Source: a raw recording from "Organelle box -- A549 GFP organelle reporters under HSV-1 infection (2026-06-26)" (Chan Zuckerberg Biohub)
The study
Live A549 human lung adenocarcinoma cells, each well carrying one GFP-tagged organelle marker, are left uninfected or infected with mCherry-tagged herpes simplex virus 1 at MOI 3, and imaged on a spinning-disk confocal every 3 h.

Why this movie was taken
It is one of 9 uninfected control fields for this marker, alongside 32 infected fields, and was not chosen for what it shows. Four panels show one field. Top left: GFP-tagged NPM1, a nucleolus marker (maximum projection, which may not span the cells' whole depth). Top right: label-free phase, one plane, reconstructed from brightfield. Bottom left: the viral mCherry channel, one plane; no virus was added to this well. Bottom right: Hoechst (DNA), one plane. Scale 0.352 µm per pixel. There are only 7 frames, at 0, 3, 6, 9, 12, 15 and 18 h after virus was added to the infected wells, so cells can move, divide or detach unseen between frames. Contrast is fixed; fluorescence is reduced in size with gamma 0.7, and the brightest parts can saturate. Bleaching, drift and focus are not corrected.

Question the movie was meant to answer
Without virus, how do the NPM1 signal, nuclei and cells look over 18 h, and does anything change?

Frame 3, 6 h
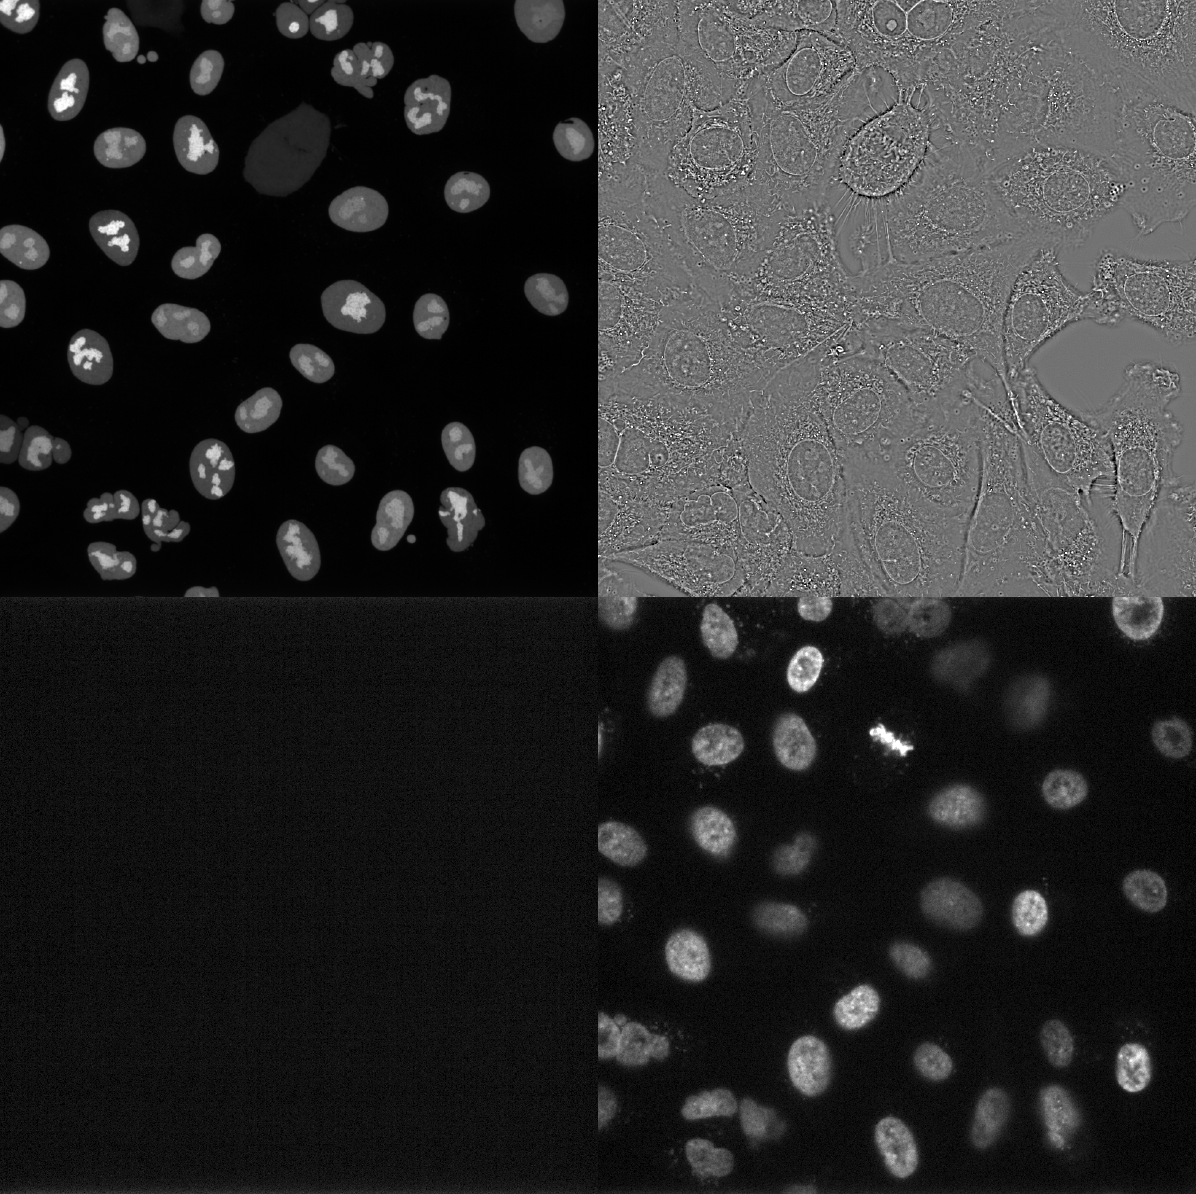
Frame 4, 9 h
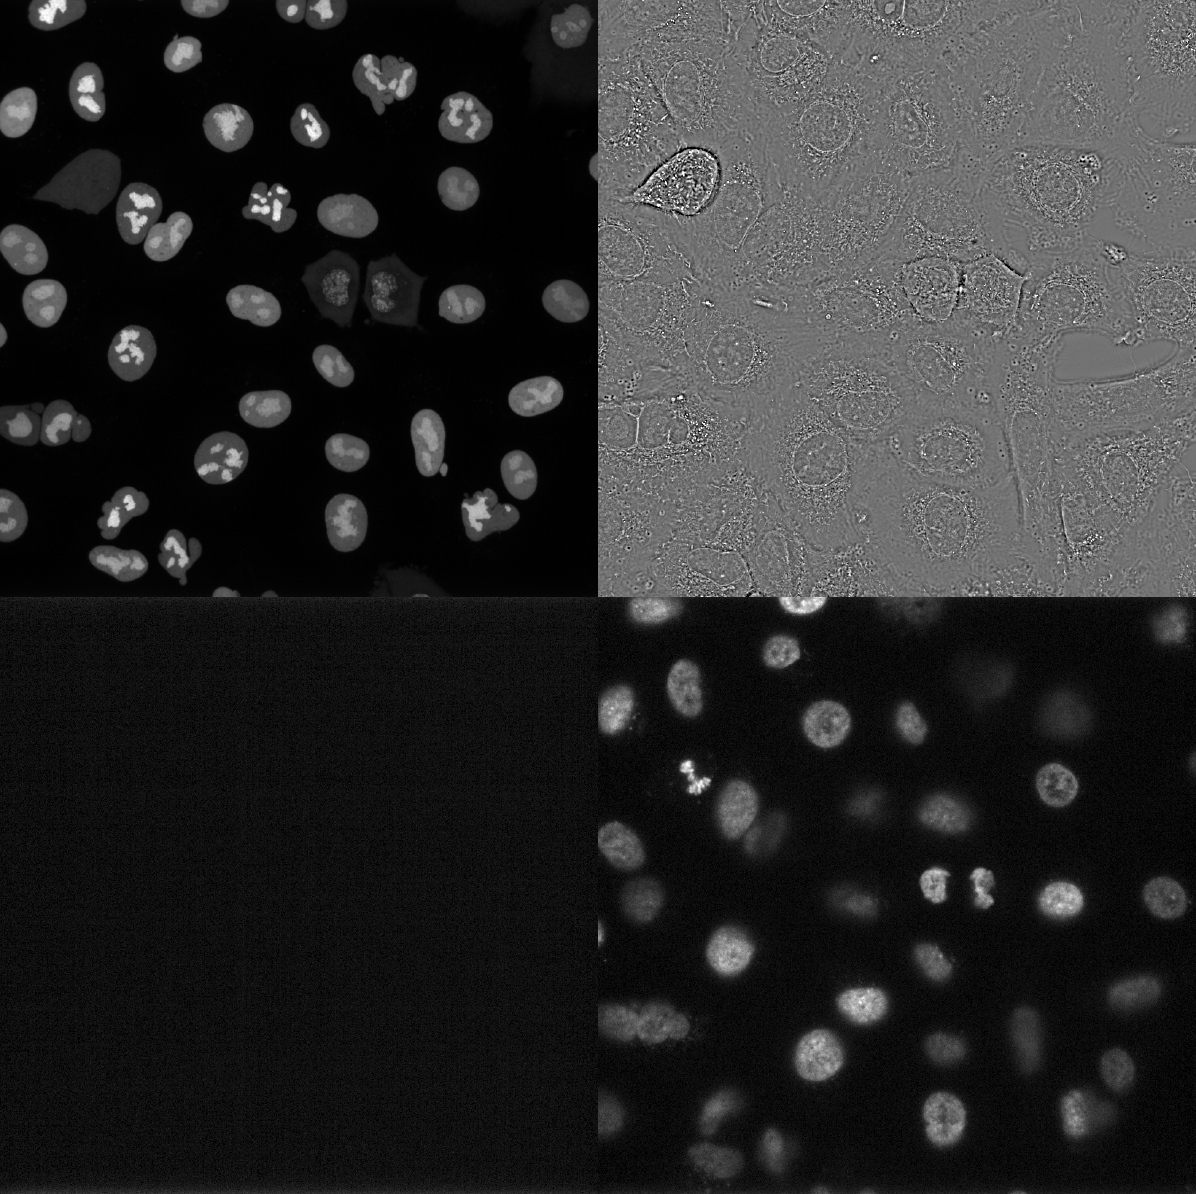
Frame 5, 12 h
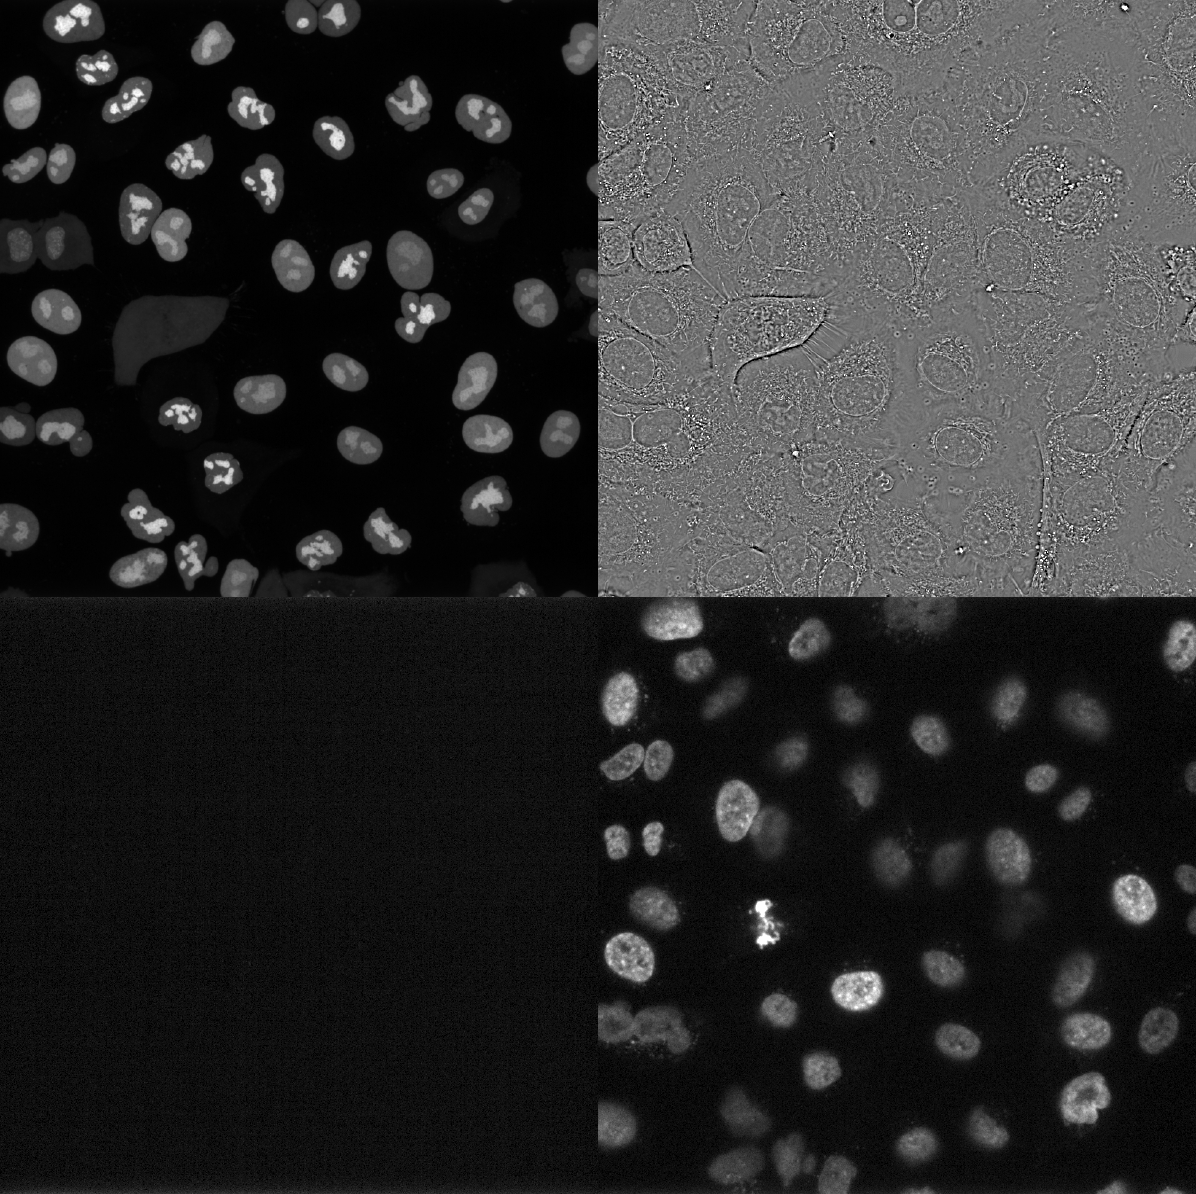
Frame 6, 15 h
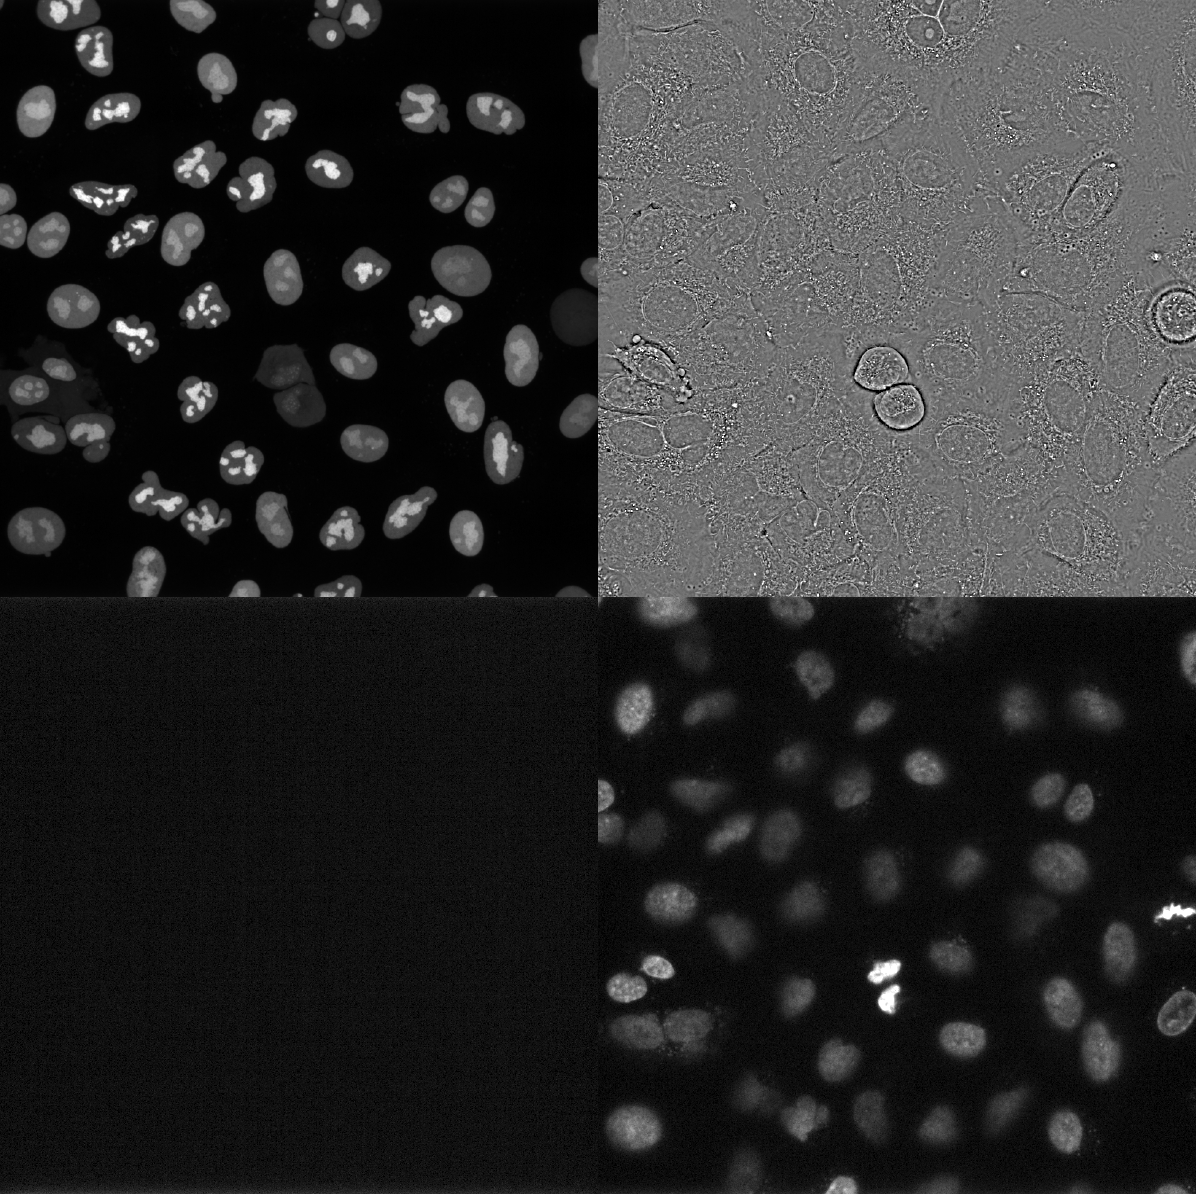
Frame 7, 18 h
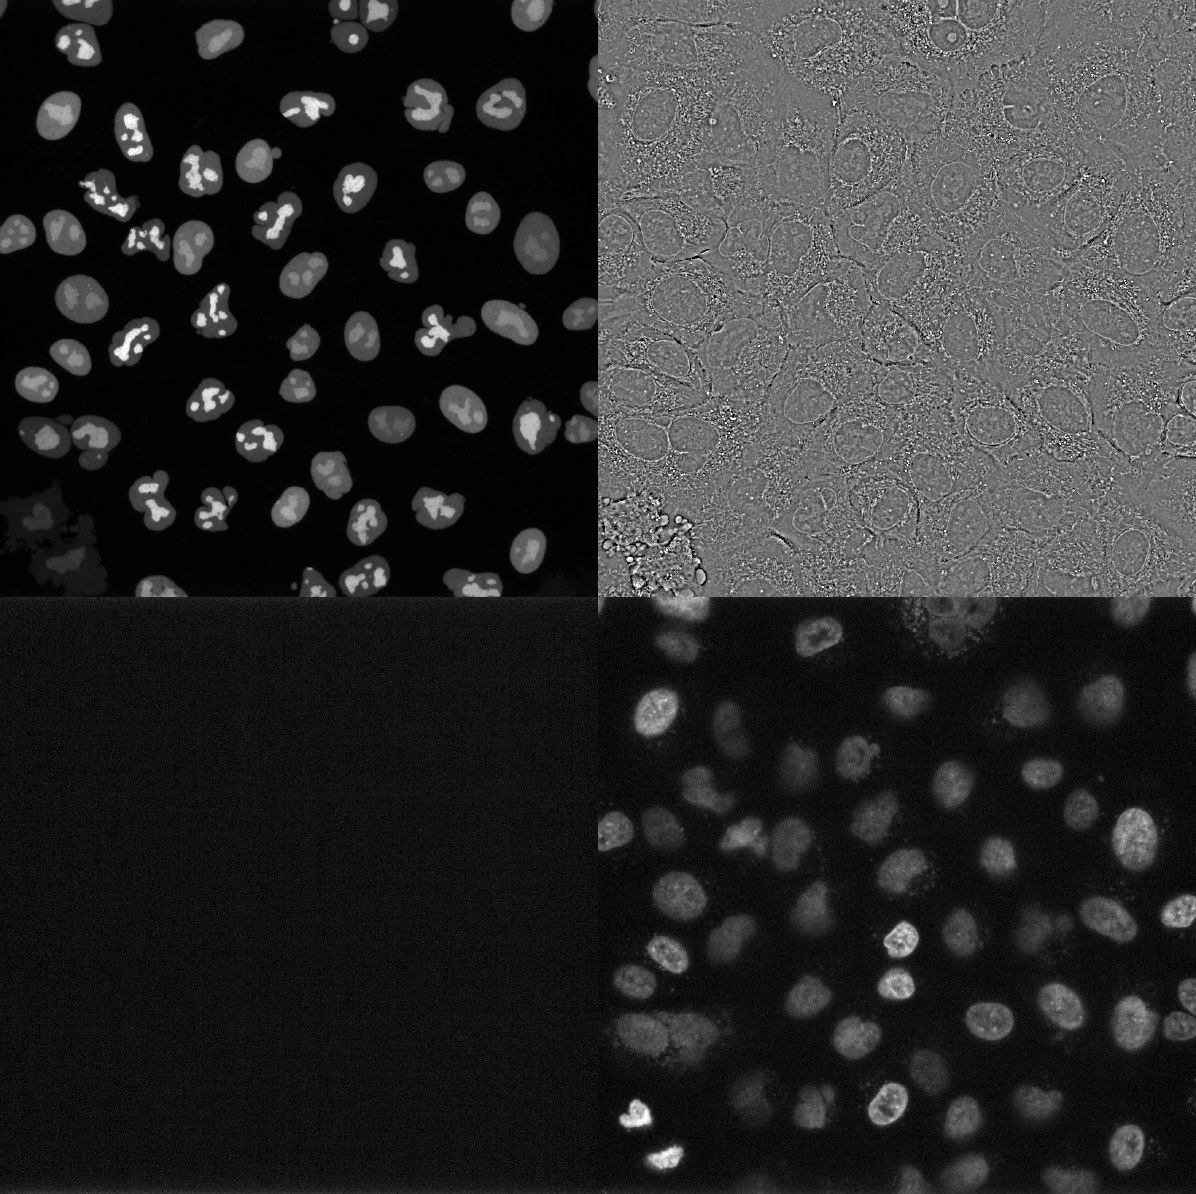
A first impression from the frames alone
Nuclear lobing appears after division mainly in cells with bright NPM1 nucleoli. Seen: many bright nuclei are smooth ovals early, whereas by 12-18 h most are lobed or notched; weak-nucleolus nuclei mostly stay smooth in the same field. My earlier tally was about 37% rising to 65% for bright outlines and 18% to 21% for dim ones, with repeated counting of nuclei. Inference: something during mitotic exit, such as tag load, light damage or uneven segregation, disturbs envelope reassembly selectively. Other control fields varied from a clear rise to none, and bright signal makes lobes easier to see.

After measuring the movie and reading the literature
Smooth nuclei often become lobed after dividing
In four uninfected fields of lung cancer cells, nuclei were smooth just before dividing, but 28 of 41 daughters in one cell class, told apart by its bright tagged nucleoli, were lobed soon afterwards, against 4 of 20 in the other class.

What could not be tested comes first: no untagged cells, sorted genotypes, lamin marker, finer time steps or varied light were available, so the cause is open. All four uninfected fields come from one well.

The line contains two cell classes. One concentrates NPM1-GFP in nucleoli over a dim nucleoplasm; the other is only mildly enriched. The ratio is bimodal with a trough near 2.8.

Divisions were listed automatically, with four added by hand, and checked by eye, not blind. Just before division nuclei are smooth in both classes: 0 of 20 bright and 0 of 12 weak mothers are lobed. At the first interphase frame 28 of 41 bright daughters are lobed, against 4 of 20 weak. The difference holds per division (p=0.007) and when labels are shuffled within fields (p=0.004).

Several measurements weaken the class contrast. In field_A_1_2 weak daughters lobe about as much (3 of 6 against 6 of 9). The other two fields offer only three and two weak daughters. Counts are not significant at a cut-off of 0.94 or lower, and area matching gives 9 of 16 against 4 of 16. Hoechst agrees in direction, but bright nuclei are fainter in its single plane; among better-contrasted nuclei it is 13 of 18 against 6 of 17. The maximum projection could hide lobes stacked in depth, especially in tall pre-mitotic nuclei. And 21% of large bright nuclei are lobed, so lobed mothers may have been missed.

The first reader's trend also fails. Seven of 13 bright nuclei here are already lobed at 0 h, and the fraction moves 54, 33, 40, 46, 58, 57, 52%.

Lobes may partly resolve. Ten of 22 followed lobed daughters became smooth while two of nine smooth ones became lobed, but the overall change is not significant (p=0.11) and one main-field pair worsened. Three of 17 traced bright mothers were lobed 9-15 h earlier. Bright tracks with no division in view went lobed to smooth nine times and the reverse twice, mostly in one field.

On cause, daughter shape does not follow nucleolar level or total GFP within the bright class, which speaks against graded tag load. Lobing at 0 h speaks against light as the main cause, though later divisions gave more lobed daughters, 4/9, 10/14, 14/18. A subclone or tag genotype with larger nuclei is the preferred inference.

The record has no paper. The nearest opened paper shows misshapen nuclei born at mitotic exit under TPX2 excess (PMC7072206). What remains new is only the unequal lobing between two NPM1-GFP classes: a new case of a known kind, and a caution for using nuclear shape in this line.

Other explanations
1. Graded NPM1-GFP load harms nuclear reassembly. Against: in bright daughters solidity is unrelated to mother or daughter nucleolar level or total GFP (rho -0.02 to 0.17, all p>0.25; n=41), with a weak positive link to nucleoplasm (0.34, p=0.03). Brightest nucleoli saturate and n is small; a threshold effect of one genotype stays open. ~20%.
2. Light damage. Against as main cause: 7/13 bright nuclei lobed at 0 h in the main field, 15/30 in field_C_1_0. For: lobed bright daughters 4/9, 10/14, 14/18 in early, middle and late divisions. ~15% main cause; contributor possible.
3. Brightness or projection artefact. The contour adapts to each nucleus. A maximum projection can hide lobes stacked in depth, or a tall pre-mitotic nucleus may look rounder, and overlapping nuclei can mimic lobes; clusters were excluded but 3D data were not available. Single-plane Hoechst agrees in direction but is unevenly focused. ~15% for the class contrast.
4. Smaller daughters score as more lobed, or the weak class was sampled too thinly (20 daughters). Area-matched 9/16 vs 4/16 is a weaker contrast. ~20% for the class contrast.
5. Segregation errors or higher ploidy in the bright class. Larger nuclei fit; mitotic figures were too few and mostly of unknown class. Untested, ~30% as mechanism, compatible with the best explanation.
6. Crowding. Not measured. ~10%.

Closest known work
Nearest: PMC7072206 (opened, passages; first search words missed): excess TPX2 in RPE-1 disturbs nuclear reformation at mitotic exit, giving doughnut-shaped daughter nuclei and defective lamin B1 without more segregation errors. Same: misshapen nuclei arising at mitotic exit. Differs: induced, different protein, doughnuts, no natural cell classes.
PMC13761373 (opened, passages): nuclear blebs in mouse fibroblasts typically form within 12 h after mitosis; many need the next mitosis for reabsorption. Same: deformation timed from mitosis. Differs: blebs rather than whole-nucleus lobes.
PMC5870926 (opened, passages): KPNA7 depletion gives spindle defects and lobulated nuclei in cancer cells. Differs: depletion, shape not followed through division in the passages read.
PMC13672370 (abstract only): mitotic slippage gives deformable, unstable nuclei. Differs: genome doubling without division.
PMC7408173 (abstract seen; opened but search words not found): H2A.Z deposition needed for nuclear reassembly.
Left as new: only the unequal lobing of daughters between two NPM1-GFP classes in one A549 reporter line; not found in ten or fewer searches of open papers.

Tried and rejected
Population rise 37 to 65%: not reproduced. Dose dependence within class: none found. Brightness bias: class-adaptive contour; Hoechst helps only partly because bright nuclei are dimmer in that plane. Light as sole cause: lobing at 0 h. Size bias: contrast weakens to 9/16 vs 4/16. Cut-off sweep: not significant at 0.94 or below. Firm claim that lobes resolve: withdrawn to suggestive after the follow-up of daughters (p=0.11) and a visual check of the 11 switching tracks, where other3 t35 still looks notched at the end. Events dropped as touching, clustered, ambiguous, edge or false: e1, e19, e22, e23, e28, e35, e36, e39, e40, e43; a further one, e32 and others at an edge, lost only the edge daughters; e15, e30, e37 left out of or limited in daughter scores because still re-forming. Mitotic figures: too few.

